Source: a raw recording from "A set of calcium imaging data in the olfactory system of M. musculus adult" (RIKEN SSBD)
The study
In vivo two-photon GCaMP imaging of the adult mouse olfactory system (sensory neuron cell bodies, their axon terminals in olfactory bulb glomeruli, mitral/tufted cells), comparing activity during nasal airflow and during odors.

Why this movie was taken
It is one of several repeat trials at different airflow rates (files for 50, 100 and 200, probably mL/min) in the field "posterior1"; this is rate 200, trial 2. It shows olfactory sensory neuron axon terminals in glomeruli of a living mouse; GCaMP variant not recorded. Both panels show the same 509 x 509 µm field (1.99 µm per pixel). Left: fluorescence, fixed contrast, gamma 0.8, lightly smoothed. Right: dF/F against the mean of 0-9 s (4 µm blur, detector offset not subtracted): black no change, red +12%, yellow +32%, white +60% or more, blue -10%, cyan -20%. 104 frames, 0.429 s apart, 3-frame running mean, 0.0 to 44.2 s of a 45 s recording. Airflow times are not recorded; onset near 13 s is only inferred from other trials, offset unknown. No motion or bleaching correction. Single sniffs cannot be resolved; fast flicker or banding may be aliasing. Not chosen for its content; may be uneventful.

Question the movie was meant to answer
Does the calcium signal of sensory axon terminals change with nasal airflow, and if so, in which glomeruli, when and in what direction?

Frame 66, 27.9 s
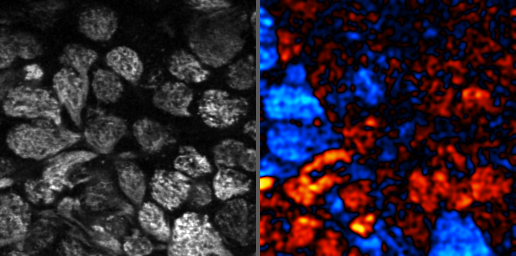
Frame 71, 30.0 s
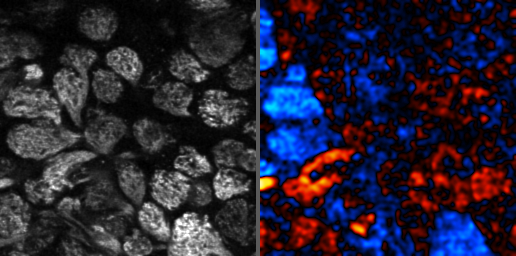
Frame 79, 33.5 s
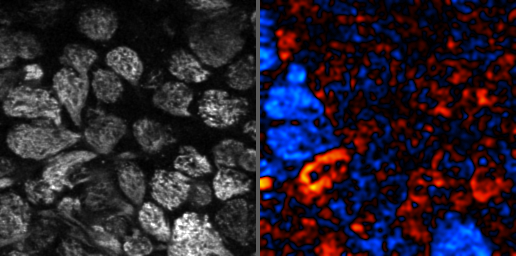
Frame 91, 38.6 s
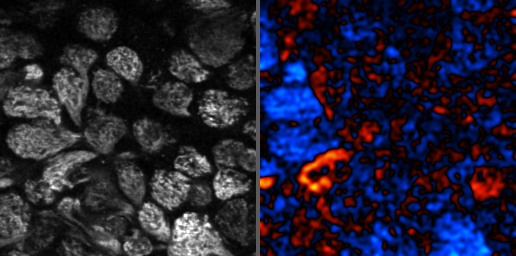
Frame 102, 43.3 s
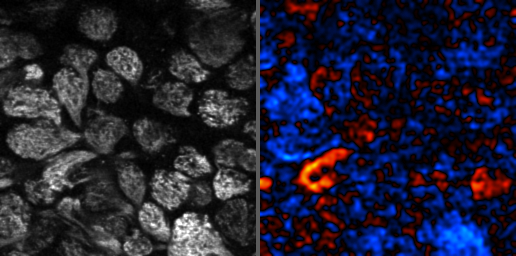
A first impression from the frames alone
One glomerulus is suppressed only after the airflow response ends. Seen: this glomerulus does not join the early suppression. It falls to about 9% below baseline by 27.9 s, after the excited terminals have dropped, deepens to about 12-13% by 38-43 s, then begins to return. Earlier-suppressed neighbours are recovering over the same period, and the notes say it recurs to varying degree in other trials at this rate. Inference: it may be an offset response, for example a post-stimulus pause in these neurons, delayed lateral inhibition, or a low-gain excitation that masked suppression during flow. Its small size and high brightness make it vulnerable to axial drift.

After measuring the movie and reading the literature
One nerve-ending cluster dims after nasal airflow stops
In a mouse's smell centre, one small bright cluster of nose-nerve endings hardly changes while air is blown through the nose, then dims by about a tenth when the air appears to stop (clearly in 5 of 6 recordings of the same spot); why it does so is not settled.

First, what could not be tested: no movie had another flow duration or no flow, so offset-locking cannot be told from a fixed time in the recording, and the cause is untested. All six movies show one glomerulus in one field.

In this field, sensory axon terminals brighten, dim or hardly change during airflow. One small bright glomerulus hardly changes in flow and dims later, clearly in 5 of 6 movies and weakly in 50_1. In this movie it is at -2.5% at 20-23 s, when suppressed neighbours are at -19 to -25%, then falls to -10.8% at 27-29 s and -14.6% at 38-41 s. 'Only after' is slightly strong, since a small decline begins in flow. Half-fall is at 26.2-27.5 s, 2-3 s after the inferred offset. Steps are about -12 points in four rate-200 trials, -14.7 at rate 100, -4.1 at rate 50. The size depends on the reference: against the median glomerulus it is only -4 to -12.

Processing is unlikely to have made it. The 3-frame running mean (1.3 s) cannot create a fall lasting 15 s, the grey panel (no baseline division) and dF/F panel agree, and no target pixels saturate here. The short baseline and undisclosed detector offset affect size, not timing. Focus can be tested because the movies fall into two focal planes: the fall does not follow their difference and leaves the glomerulus's pattern unchanged. A patch above the target rises after flow in 6 of 6 movies, against whole-field shading.

Unmasking of suppression shared with neighbours is the best reading, at about 50%. Of 35 other glomeruli, four track the target's post-flow level across six trials at r>0.9, and all four are slow-suppressed. A slow-suppressed trace minus a fast-recovering one, with coefficients from the other movies, predicts held-out 200_2, 200_3, 200_4 and 100_4 (R2 0.64-0.77) better than a pure offset step (0.21-0.57).

Against it: the step wins in 200_1 (0.57 against 0.29); both fail in 50_1; within rate 200, non-responding glomeruli track the target just as well (r 0.99), so trial-wide drift may contribute; no onset bump rises above noise; the target ends 3-4 points below its neighbour in three movies. The pair was picked from several hundred, and cancellation must be nearly exact. A true offset pause remains at about a third.

The probable source, Iwata et al. 2017, could not be read. The nearest paper opened is fly work on post-odour patterns in receptor axons (PMC5960692). What is left as new is a single mouse case with airflow.

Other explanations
1. True offset suppression (about 33%): post-stimulus pause of this receptor type or delayed presynaptic inhibition. For: flat in flow, break near offset; a pure offset step beats the mixture in 200_1; in three movies it ends 3-4 points below its neighbour. Against: worse held-out prediction in 200_2, 200_3, 200_4 and 100_4, with the caveat that the step model cannot adapt its size to the trial.

2. Focus shift (about 5%). For: small bright object; the movies fall into two focal planes. Against: using the plane difference as template, its coefficient in this movie moves only from 0.021 to 0.027 while the scale falls from 0.983 to 0.874; the target is only 4% brighter in one plane; the fall occurs in both planes. Limit: covers only that depth difference.

3. Bleaching, vessel shading or whole-field drift (about 9%). For: within rate 200, control glomeruli share the trial-to-trial ranking, and the step shrinks to 5-9 points there after median correction. Against: controls stay within a few per cent, 200_1 returns to baseline by 38 s, borders follow single glomeruli, and a patch above the target rises after flow in 6 of 6. Haemodynamics not measured.

4. Bleed-through from the coarse neighbour (about 3%). Against: surround is 7-8% of target fluorescence and the time course differs.

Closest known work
Nearest opened: PMC5960692 (passages). Drosophila receptor-neuron axons in glomeruli show stimulus-specific post-odour patterns unlike the odour pattern; some go negative during odour, sometimes followed by positive off responses. Same: sensory axon terminals, change at offset. Differs: fly, odour; no passage read describes suppression confined to the post-stimulus period. What is left as new: the case in a mouse, with airflow, in one glomerulus.

PMC7335155 (opened): mouse OSN axon and soma imaging; antagonism in odour mixtures; cites Inagaki, Iwata, Iwamoto and Imai 2020, 'Widespread inhibition, antagonism, and synergy in mouse olfactory sensory neurons in vivo' (known by title only, not found openly). Differs: odour, no offset suppression in passages read.

PMC6597857 (opened): inhalation-linked suppression in mitral/tufted cells, including to clean air. Differs: downstream cells.

PMC7378796 (opened): sniff-locked OSN activity, partly mechanosensory. Differs: respiratory rhythm.

PMC11021479 (opened): suppression in cortical feedback boutons, not OSNs.

PMC7073388, PMC9352350: opened, OSN glomerular imaging, no match in passages read.

PMC5676773 (abstract only): odour-evoked inhibition of fly sensory neurons.

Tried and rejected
Focus template: no focus signature. Drift, saturation: negligible in this movie. Strongly excited glomerulus as the mask: R2 only 0.5-0.65 at rate 200 with slow suppressed partners, negative in most rate-200 movies with the fast-recovering one. Onset bump as evidence of hidden excitation: dropped, not above noise. Trial-by-trial tracking within rate 200: dropped as evidence, because control glomeruli track as well. Other glomeruli like it: among 36 regions in the rate-200 average, the only others below -4% after flow were already at -18 to -26% in flow. Link to the end of excitation: in 100_4 and 50_1 a reference excited glomerulus adapts early, yet the half-fall is at 26.6 and 27.5 s (50_1 weak).

